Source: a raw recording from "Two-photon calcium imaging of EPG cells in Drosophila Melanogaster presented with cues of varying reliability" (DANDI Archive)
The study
The authors image EPG neurons, the head-direction (compass) cells of the Drosophila central complex, in head-fixed flies walking on an air-supported ball, with a bright stripe and/or wind as direction cues. They ask how cue reliability shapes the head-direction signal and how cues are combined and learned.

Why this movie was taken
It is one of many recordings, not chosen for its content. Adult female fly 38 (60D05/GCaMP7f) has wind as its only direction cue, in closed loop (the cue moves with the fly's own turns), after a block pairing stripe and wind. GCaMP7f brightens with calcium, a proxy for activity. The protocerebral bridge runs across the frame; each half maps the full circle of directions. Top: fluorescence, mean of 12 planes. Bottom: rise above each pixel's 20th percentile in this clip, more smoothed; leftover brain movement also shows there. 183 frames, 0 to 59.48 s, about 0.33 s apart, each averaging 3 volumes; rotated, motion-corrected, fixed contrast. Scale not recorded. Ball heading, sampled every 1.5 s: nearly constant to 13.5 s, turns between then and about 49.5 s (largest steps reached by 15, 18, 36 and 48 s), then constant.

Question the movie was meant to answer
How is EPG activity distributed along the bridge over time, and does it relate to the fly's turning when wind is the only cue?

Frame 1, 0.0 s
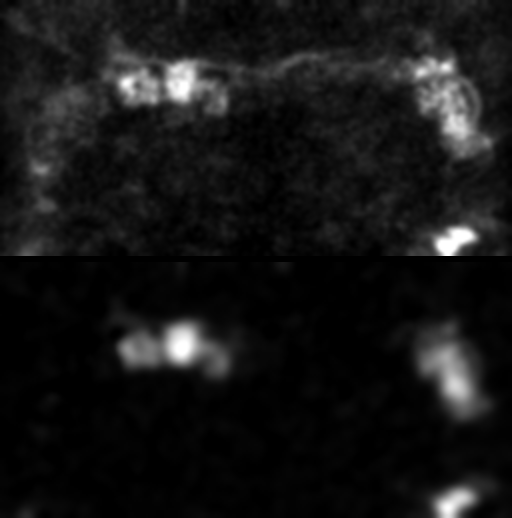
EPG neurons form the fly's compass. Known anatomy gives each cell dendrites in one wedge of the ellipsoid body and an axon to one protocerebral-bridge glomerulus, so neighbouring glomeruli represent neighbouring headings. In established ring-attractor models, local excitation and broad inhibition sustain one bump of activity. Turn-related inputs rotate it, while sensory inputs, including wind-responsive ring neurons, anchor it. Because each bridge half carries a full copy of the circle, one bump should appear twice. This block asks how well wind alone, after pairing with a stripe, holds and steers it.

The compass already holds a localized estimate. GCaMP7f calcium is high in a few adjacent glomeruli in each half, while the midline carries only a faint fibre and most of the far arm on the bump's lateral side is dim. One bump sits in the medial part of its half and its partner lies farther out along the other arm. This asymmetry fits the known map, in which both copies run in the same direction across the bridge. The very bright body at the frame edge below that arm could be a lateral glomerulus or another EPG structure, so I would not count it as a bump. The ball heading is nearly constant, so a stable compass should leave this pattern in place for now.

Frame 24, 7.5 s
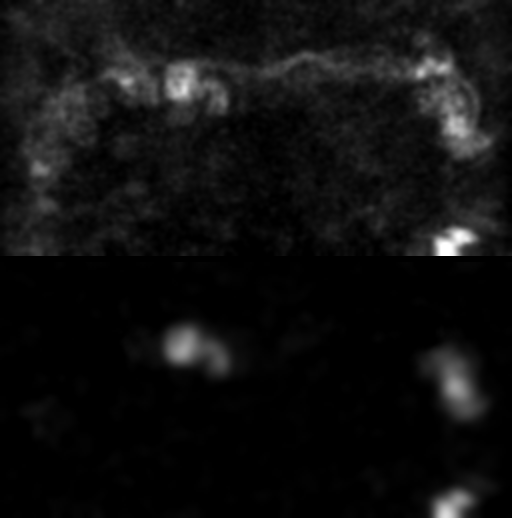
The compass keeps its heading estimate, but the bump weakens and narrows. Each peak stays in the same glomerulus, as expected with the ball heading within a few degrees of its starting value, while EPG calcium declines gradually in both halves, by roughly 40% at one peak and 25% at the other. In the medially placed bump, the lateral flank loses most of its rise while the peak and the glomerulus on its midline side persist. In the partner, the flank nearer the midline fades more than the outer part. Activity is therefore lost from the corresponding edge of both copies, so the bump's centre shifts slightly, by about 15°, without the peak jumping, which supports the shared-map reading.

A decline over several seconds outlasts GCaMP7f's own decay, so excitatory drive to the ring has probably fallen. E-PG bump amplitude is known to scale with turning speed [PMC5440168], and the ball hardly turns here; walking speed isn't given. Bleaching alone would not strip one flank selectively. The brief distortion at 1.3 s is brain movement, not a compass event.

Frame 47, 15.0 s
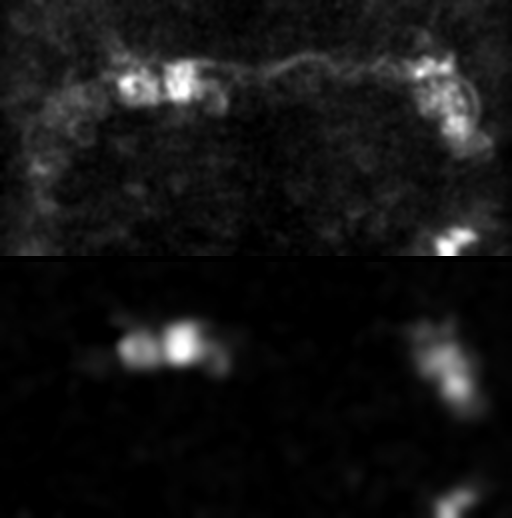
The compass first holds its estimate, then is re-energised and begins to rotate. Through 12.4 s both bumps stay weak and in place while the ball heading is nearly constant, so the ring sustains a heading even at low activity. EPG calcium then climbs in both copies from 12.7 s. For the first two-thirds of a second the midline-side neighbour of the medially placed peak and the partner's outer end gain, a slight shift one way. From 13.7 s the lateral neighbour switches on instead, and by 15.0 s it is strong while the midline-side glomerulus has faded. In the partner, the outer end dims as glomeruli nearer the midline gain. Both copies thus shift the same way along the bridge, by about 30° or two-thirds of a glomerulus, since the main peak stays put.

The strengthening starts while the ball is still within a few degrees of its resting heading, so drive rises before most of the turn. Renewed walking could supply it. Between 13.5 and 15.0 s the ball turns by 58°, about twice the bump's shift, so the compass follows in the right sense at first but lags or under-rotates. PEN neurons, known to carry turn signals to neighbouring wedges, probably pushed the bump. Closed-loop wind changes with the same turn and could contribute.

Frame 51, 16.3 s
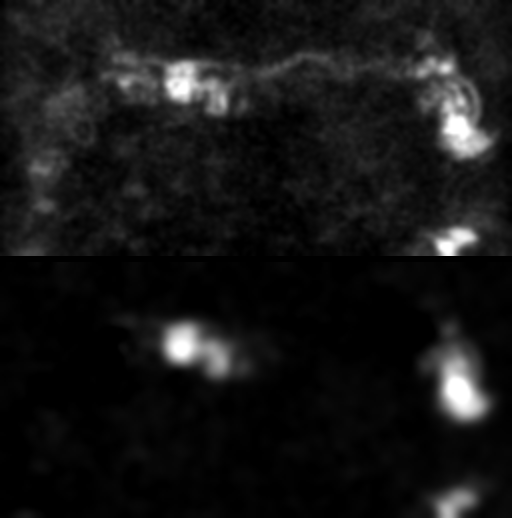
The compass reverses direction: having edged one way by 15.0 s, the bump now moves back to where it lay before the turn, or slightly past it. In the medially placed bump, EPG calcium drains from the lateral glomerulus over about a second, while the midline-side neighbour is already brighter by 15.4 s and the next glomerulus toward the midline shows a faint rise by 16.3 s. The main peak stays put, so the centre moves by about 30°, less than a glomerulus. The partner loses activity near the midline and gains strongly at its outer end, so both copies again shift in the same direction along the bridge.

Because one flank gains as the other fades, this is a redistribution, not a general rise in drive. The ball does not make a matching turn back in its samples, which read 51° at 15.0 s and 44° at 16.5 s. Either the fly swung out farther and back between samples, or the bump slipped against the ball. Whatever happened in between, the net result is that the bump is back near its starting glomeruli while the heading is about 45-50° away from its starting value. PEN input from a brief counter-turn, or wind pulling the estimate to a new alignment, could each produce that. The fading flank may trail the spiking, since GCaMP7f decays slowly.

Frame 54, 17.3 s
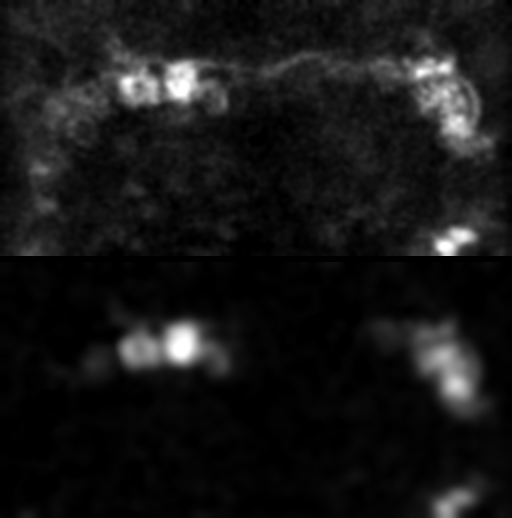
The compass swings back again, in the same direction as at 15.0 s, and by 17.3 s has regained the position it reached then. In the medially placed bump, the lateral neighbour of the main peak starts to regain EPG calcium by 16.7 s and is strong by 17.3 s, with a faint rise one glomerulus farther out, while the midline-side neighbour fades. The partner loses much of its outer-end activity, mostly after 16.7 s, gains toward the midline and begins to recruit cells one glomerulus beyond its previous reach. It is now broad and lower, probably because newly driven EPG cells overlap with slowly decaying GCaMP7f in those just abandoned.

Matching shifts in both copies argue for rotation of one bump rather than local brightening or brain movement. Turn-signalling PEN input is the likely push, and this shift falls at the start of the interval (16.5-18 s) in which the ball turns by 163°. Wind moving with that turn could pull the same way, and the coarse heading samples cannot separate the two.

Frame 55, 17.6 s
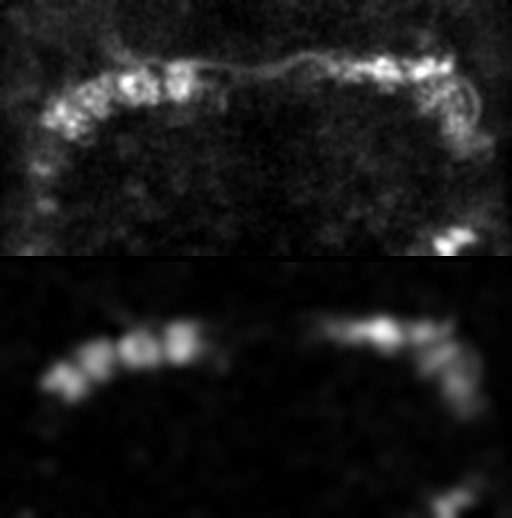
The compass now makes a fast rotation, where the earlier swings only moved it by about two-thirds of a glomerulus. In the medially placed bump, EPG cells in the next two lateral glomeruli switch on strongly within one frame, while the long-standing main peak drops for the first time since the turning began. In the partner, the outer end fades and the peak jumps inward to a glomerulus nearer the midline that was almost silent at 17.3 s. Both copies travel the same way, and their centres advance by a little more than one glomerulus. With about 45° per glomerulus in the known map [PMC5440168], that is 45-60° in a third of a second, or some 160° per second, a speed typical of a brisk turn.

Strong one-sided PEN drive is the likely cause, as the ball turns from 44° to 207° between 16.5 and 18 s, though wind may assist. The nearly even four-glomerulus arc is probably a smear, from volume averaging and slow GCaMP7f decay behind a moving bump, so its width should not be read as heading uncertainty.

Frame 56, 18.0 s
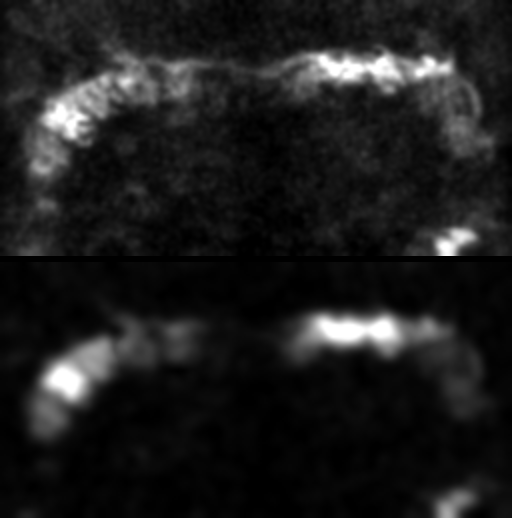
The compass keeps rotating the same way and gathers back into a compact bump. In the half where the bump began near the midline, EPG activity now peaks in the most lateral glomerulus of the 17.6 s arc. The next one outward has switched on, and the two glomeruli nearest the midline have lost about half of their rise. The partner's outer arm fades while glomeruli closer to the midline brighten strongly. Both copies advance by roughly another glomerulus, so the first bump now lies laterally and its partner medially.

The weakening of the trailing end of the arc supports reading it as a moving bump's smear. Ring-wide inhibition probably silences the abandoned EPG cells as PEN input excites those ahead. The brighter peaks suggest stronger drive, consistent with active turning. From 16.5 to 18.0 s the ball turns by 163° and the bump moves by about 140°, nearly keeping pace, though wind may contribute. The bright body at the frame edge barely changes as the bump leaves the nearby arm, so it does not behave like part of the bump.

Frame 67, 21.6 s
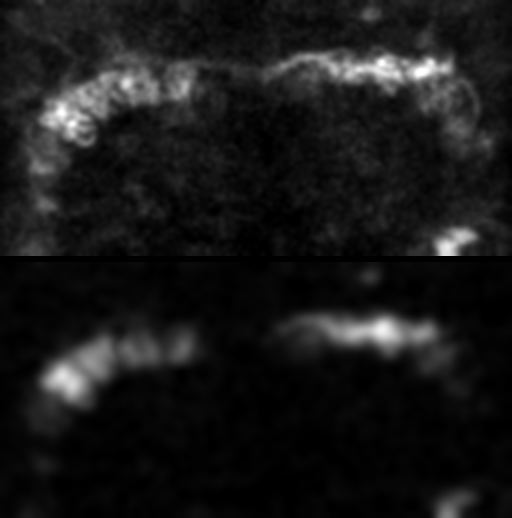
The compass finishes its rotation, holds the new heading for about a second, then weakens and moves partway back. By 18.6 s the laterally placed bump has gained in its outermost glomerulus while the abandoned medial ones fall nearly silent, and the partner brightens on its midline side. Both copies then stay compact through 19.6 s, as the ball holds at 207-208°. By 20.3 s EPG calcium drops at both peaks. The first bump loses its outer glomerulus and begins to regain two medial ones, while the partner's maximum moves laterally, so by 21.6 s both centres have returned by roughly one glomerulus.

The fly is turning back: the ball heading falls from 208° at 19.5 s to 179° at 21 s and goes on falling to 152° at 22.5 s, and the bump follows in the opposite sense to the fast rotation. PEN input has therefore probably changed sides, with wind moving alongside. Lower peaks suggest less excitatory drive during this slower turn. At some 20° per second, decaying GCaMP7f would leave only a short trail, so it cannot explain the low, broad arc at 21.6 s alone. The arc may reflect a less certain estimate under wind alone, or small back-and-forth movements averaged together.

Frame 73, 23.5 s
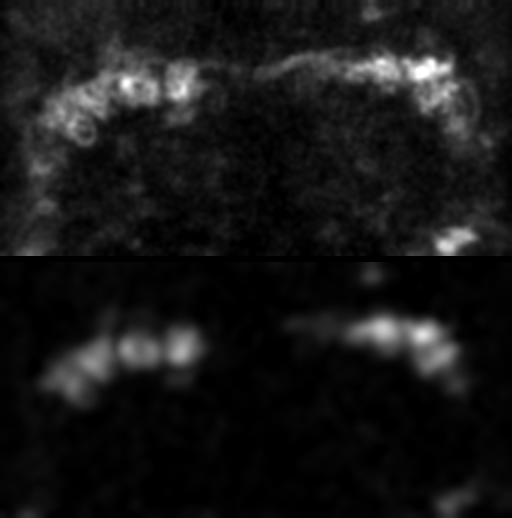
The compass keeps moving back toward the arc it occupied before the fast rotation, slowly and without regaining a sharp peak, because the fly is still turning back. The ball heading falls from 152° at 22.5 s to 135° at 24 s, after 179° at 21 s. In the half where the bump had moved laterally, EPG calcium drains steadily from the outermost active glomerulus while the one at the midline end of the arc gains, mostly by 22.6 s, and becomes the brighter end. The two between change less. The partner's midline side fades as its outer glomeruli brighten, so both copies shift the same way, by roughly one glomerulus over two seconds.

The bump's shift of some 35° is of the same order as the ball's rotation over these two seconds, so the ring is integrating even this gentle turn, through opposite-side PEN input, the moving wind or both. At that pace GCaMP7f decay should leave little trail, so the persistent four-glomerulus arc supports genuinely broad activity or small unresolved heading swings. Activity passes from one end of the arc to the other instead of travelling as a compact peak, which suggests weak drive and loose competition within the ring.

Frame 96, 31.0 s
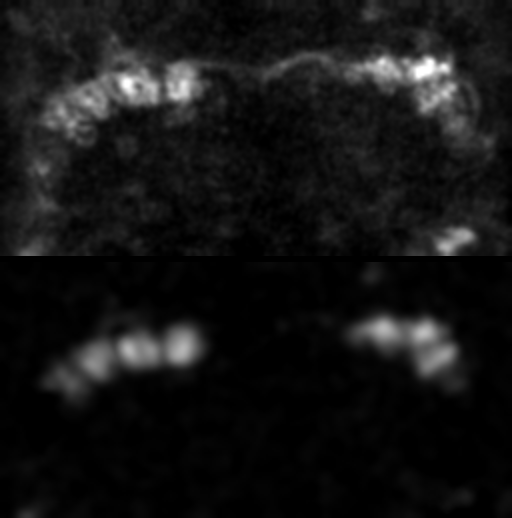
The compass now swings back and forth within the same arc instead of settling. The drift toward the pre-rotation arc continues to 24.8 s, concentrating EPG calcium in the glomerulus at the midline end of one half's arc and in the outer glomeruli of the partner. The bump then reverses: by 27.5 s the first half is brightest at or near its lateral end and the partner near its midline side. It swings back through 28.4 s to an extreme at 29.1 s, forward again at 30.4 s, and by 31.0 s it is returning once more. Each swing shifts the centre by roughly a glomerulus, in the same direction in both copies, with little net change.

Small alternating turns probably drive the swings, relayed by left and right PEN cells. The ball heading rises from 135° at 24 s to 148° at 27 s, falls to 137° at 28.5 s and rises again to 142° at 30 s, each time in the bump's direction. These sampled turns of 5-13° are smaller than the bump's swings of 35-55°. Samples 1.5 s apart may miss the extremes, or an unsteady wind input may enlarge the swings. Unresolved movement can account for some of the breadth, though even the extremes remain broad.

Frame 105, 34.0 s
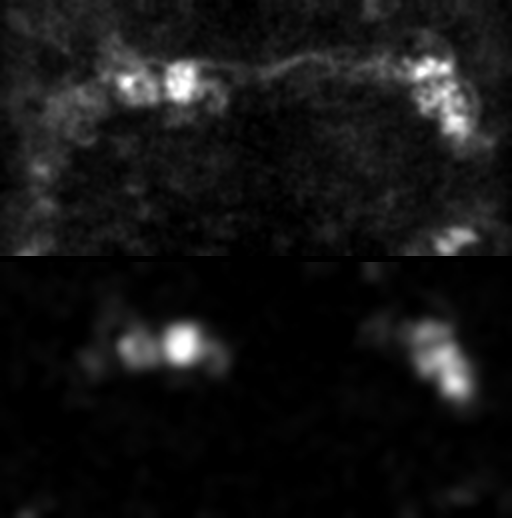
The compass stops swinging and moves one way, back toward the glomeruli it held before the fast rotation, while the bump sharpens. In the half where it had spread laterally, EPG calcium drains from the outer glomeruli first. The glomerulus that ends as the clear peak brightens gradually, and by 34.0 s its midline-side neighbour shows a faint rise. The partner loses its midline-side activity over about two seconds while its outer end gains, most strongly after 33.3 s. Both copies thus shift together, by about one glomerulus in three seconds.

The fly is turning back again. The ball heading falls from 148° at 31.5 s to 118° at 33 s and 92° at 34.5 s, so the drift is the compass following a turn, through PEN cells, the wind that moves with it, or both. The bump has returned almost to its starting glomeruli although the heading is still some 90-100° from its starting value, so the alignment between ring and world differs from that of the first 13 s. The peaks rise as the flanks fall silent, so excitatory drive has probably recovered and ring inhibition is again suppressing the competing cells. The bump narrows while still travelling, which suggests the earlier breadth came from back-and-forth swings or weak drive, not from steady movement.

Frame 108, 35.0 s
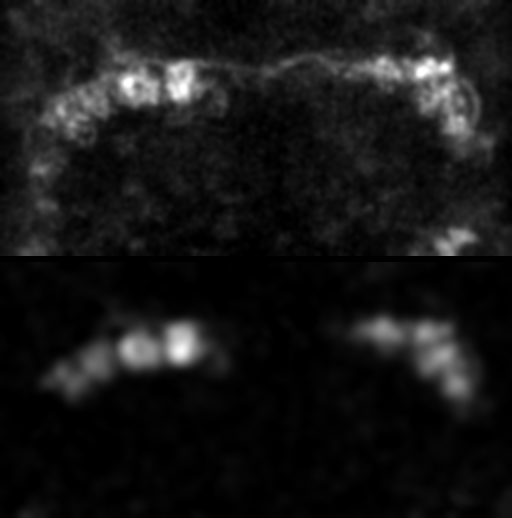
The compass first finishes its slow drift, then reverses and begins a fast rotation back toward the lateral arc. At 34.3 s EPG calcium gains in the midline-side neighbour of the first half's peak and at the partner's outer end, while the opposite flanks fade. By 34.6 s the lateral neighbour recovers, with faint rises farther out. By 35.0 s lateral glomeruli are clearly on, the midline-side neighbour has faded and the main peak has dropped slightly. The partner's outer end dims sharply as a nearly silent glomerulus nearer the midline switches on. From the turning point at 34.3 s both copies' centres shift the same way by roughly one glomerulus, mostly in the last third of a second.

The reversal coincides with the lowest sampled ball heading, 92° at 34.5 s, from which the ball turns to 201° by 36 s. PEN input has probably switched sides at the start of that turn, though wind could contribute. As at 17.6 s, the elongated arc probably includes slowly decaying GCaMP7f behind a moving bump. Genuine broadening remains possible until the bump regathers.

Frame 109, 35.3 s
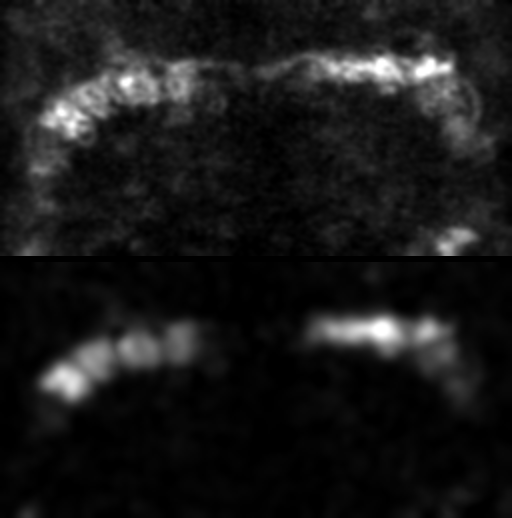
The compass is now in full rotation toward the lateral arc. In the half where activity peaked nearest the midline, that glomerulus loses half its rise in one frame, while the lateral end of the arc goes from weakest to strongest, so the peak jumps three glomeruli. The partner's outer end loses more than half its activity as EPG cells nearer the midline brighten strongly, including in tissue that was nearly dark at 35.0 s. Both copies move the same way along the bridge.

Activity across the first half now grades from bright at the leading end to dim at the trailing end. Such a wake is expected when GCaMP7f decays behind a moving bump, so genuine broadening looks less likely. The arc's centre moves only about a glomerulus and probably underestimates the rotation, while the peak jump may exaggerate its speed because the bump was already moving. Sustained one-sided PEN drive fits the turn from 92° to 201° between 34.5 and 36 s, with ring inhibition probably silencing the abandoned cells. Wind could still contribute.

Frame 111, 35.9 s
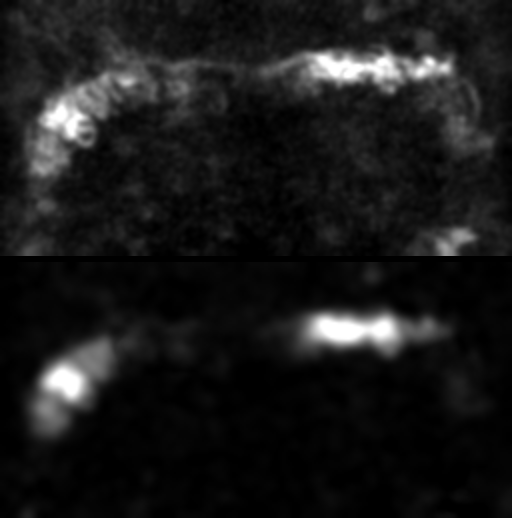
The compass regathers into a compact bump as its rotation slows. In the half where activity had reached the lateral end of the arc, the two trailing glomeruli nearest the midline lose almost half of their EPG calcium by 35.6 s and are faint by 35.9 s. The leading glomerulus strengthens and keeps the peak, and its outer neighbour switches on and continues to gain. The partner intensifies toward the midline as its outer arm empties. Both copies' centres advance by roughly one glomerulus, mostly in the first third of a second.

The trailing cells empty within about two-thirds of a second, confirming that much of the 35.3 s arc was a GCaMP7f wake. Ring inhibition probably keeps those cells silent, while stronger peaks suggest raised excitatory drive during the turn. The bump lands near where it settled after 18 s, and the ball is again near the same heading, 201° at 36 s against 207° then. The two turns differed in size, about 109° and 163°, so the landing place follows heading, not turn size. A consistent wind anchor or accurate PEN integration over the intervening turns could each produce that.

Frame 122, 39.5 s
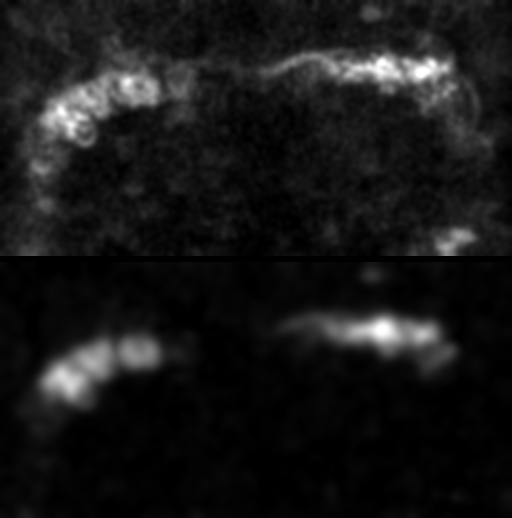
The compass holds its new heading for about two seconds, then moves partway back, repeating the hold and return seen after 18 s. Until about 38.2 s both copies stay compact, with only a slight fall in EPG calcium, while the ball stays at 201° through 37.5 s. By 38.9 s, in the half where the bump lies laterally, the outermost glomerulus is fading and one nearer the midline begins to switch on. By 39.5 s that newcomer nearly matches its lateral neighbour. The partner's midline-side activity falls, its peak moves outward, and a more lateral patch lights up. Both centres shift the same way by a little under a glomerulus.

The fly has begun to turn back: the ball heading is 187° at 39 s and 166° at 40.5 s, so the return follows a gentle opposite turn and need not be a relaxation of the ring or an anchor pulling back an overshoot. PEN cells are the likely relay, with wind moving alongside. The peaks weaken as the arc broadens, probably from reduced drive plus some GCaMP7f left behind in abandoned cells.

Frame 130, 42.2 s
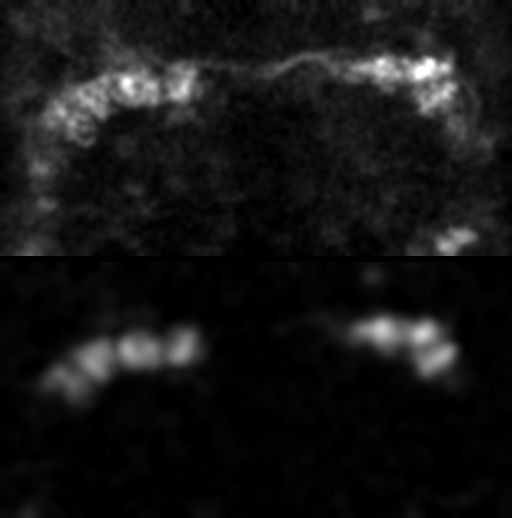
The compass continues its return toward the medial arc, then nearly stalls with activity spread out. Most of the shift falls between 39.9 and 40.9 s. In the half where the bump lay laterally, the outer glomerulus loses about half its EPG calcium between 39.5 and 40.9 s while the one nearest the midline goes from weak to clearly active. The partner's midline-side activity drains as its outermost patch gains, so both centres move the same way by roughly one glomerulus. After 41.2 s only small changes in that direction continue.

The ball does much the same: it turns from 187° at 39 s to 166° at 40.5 s, then by only 4° more to 42 s. The compass therefore slows when the fly does, as expected if PEN input or the moving wind sets its pace. The first half now holds a low, four-glomerulus arc, much like that after the first return at 21-23 s, and the heading is close to the 152° reached then. Because the arc lasts about a second after movement slows, GCaMP7f left behind is not a full explanation. Weak drive with loose competition, or small unresolved heading swings, are likelier.

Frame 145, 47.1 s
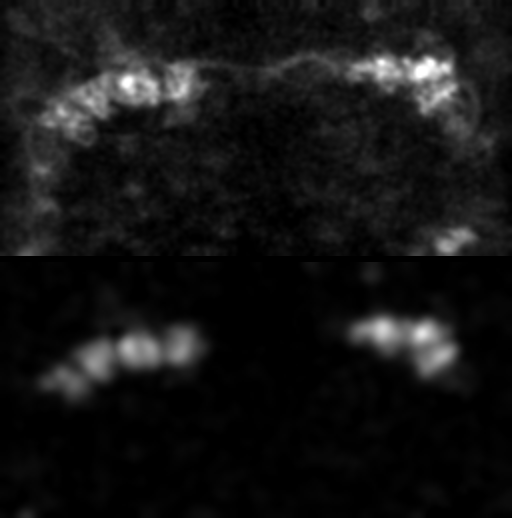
The compass leaves its broad arc, swings farther toward the medial arc, then works its way back in two steps. By 43.1 s, in the first half, EPG calcium has gathered in the two active glomeruli nearest the midline and drained from the outer two, while the partner's midline-side activity fades and its outer end extends. Both centres move by most of a glomerulus, and the bump stays compact to 44.1 s. Both copies then reverse by about 20° to 45.1 s, slip back again by 45.8 s, and reverse once more, slowly to 46.4 s and faster by 47.1 s, as the first half's outer glomeruli and the partner's midline side regain activity.

The outward swing follows a turn, as the ball goes from 162° at 42 s to 143° at 43.5 s, probably relayed by PEN cells. The heading then reads 150° at 45 and 46.5 s, so the first reversal fits a small turn back, while the swing between those samples is unresolved. It could be a brief turn or wind nudging the estimate. The faster movement at 47.1 s may begin the turn that reaches 223° by 48 s. GCaMP7f wake cannot explain breadth that grows during so slow a drift.

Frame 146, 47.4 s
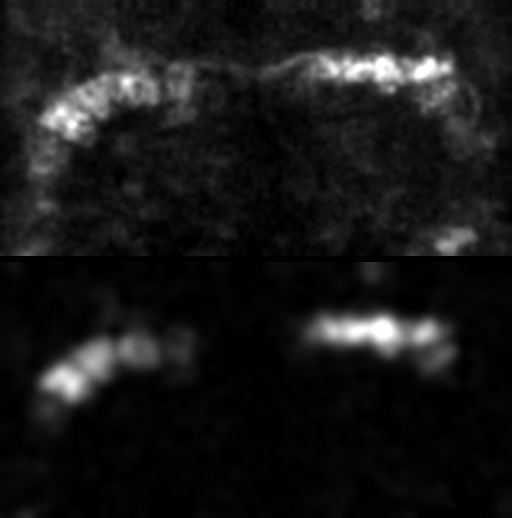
The compass goes into a third fast rotation toward the lateral arc, during the interval (46.5-48 s) in which the ball turns from 150° to 223°. In the first half, the outermost glomerulus of the arc goes from weakest to strongest in a third of a second, with a faint rise just beyond it, while the one nearest the midline loses more than half its EPG calcium and its neighbour loses about a quarter. The partner's outer end fades as EPG cells nearer the midline, nearly silent before, light up strongly. The first half's peak jumps two glomeruli, but both copies' centres advance by only about one.

The bright leading end and graded trailing end resemble 35.3 s, so a GCaMP7f wake probably accounts for much of the breadth. Brighter leading glomeruli suggest renewed excitatory drive, with one-sided PEN input pushing the bump and inhibition clearing cells behind. Wind moving with the turn could assist.

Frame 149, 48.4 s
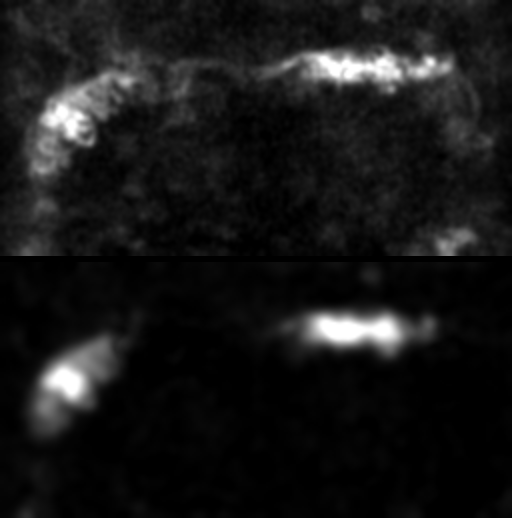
The compass completes its third fast rotation and regathers into a compact bump, mostly within the first third of a second. By 47.7 s, in the half where the bump is moving laterally, the two trailing glomeruli nearest the midline are nearly silent, the leading one is brighter and its outer neighbour has gained. The partner's midline side intensifies as its outer end fades. Both copies' centres advance by about half a glomerulus. From then to 48.4 s there is little more than further fading of trailing cells, mainly at the partner's outer end, and a faint rise along the fibre at its midline edge.

The quick clearing of the trailing cells supports the GCaMP7f-wake reading at 47.4 s, with ring inhibition probably keeping them silent. The stronger peaks fit raised drive around the turn. The bump again lands near where it settled after 18 and 36 s, and the ball headings agree: 207°, 201° and now 223°, reached by turns of 163°, 109° and 73°. The fly thus returns to a similar heading and the compass maps it to nearly the same glomeruli for 30 s, whether by wind anchoring or by PEN integration.

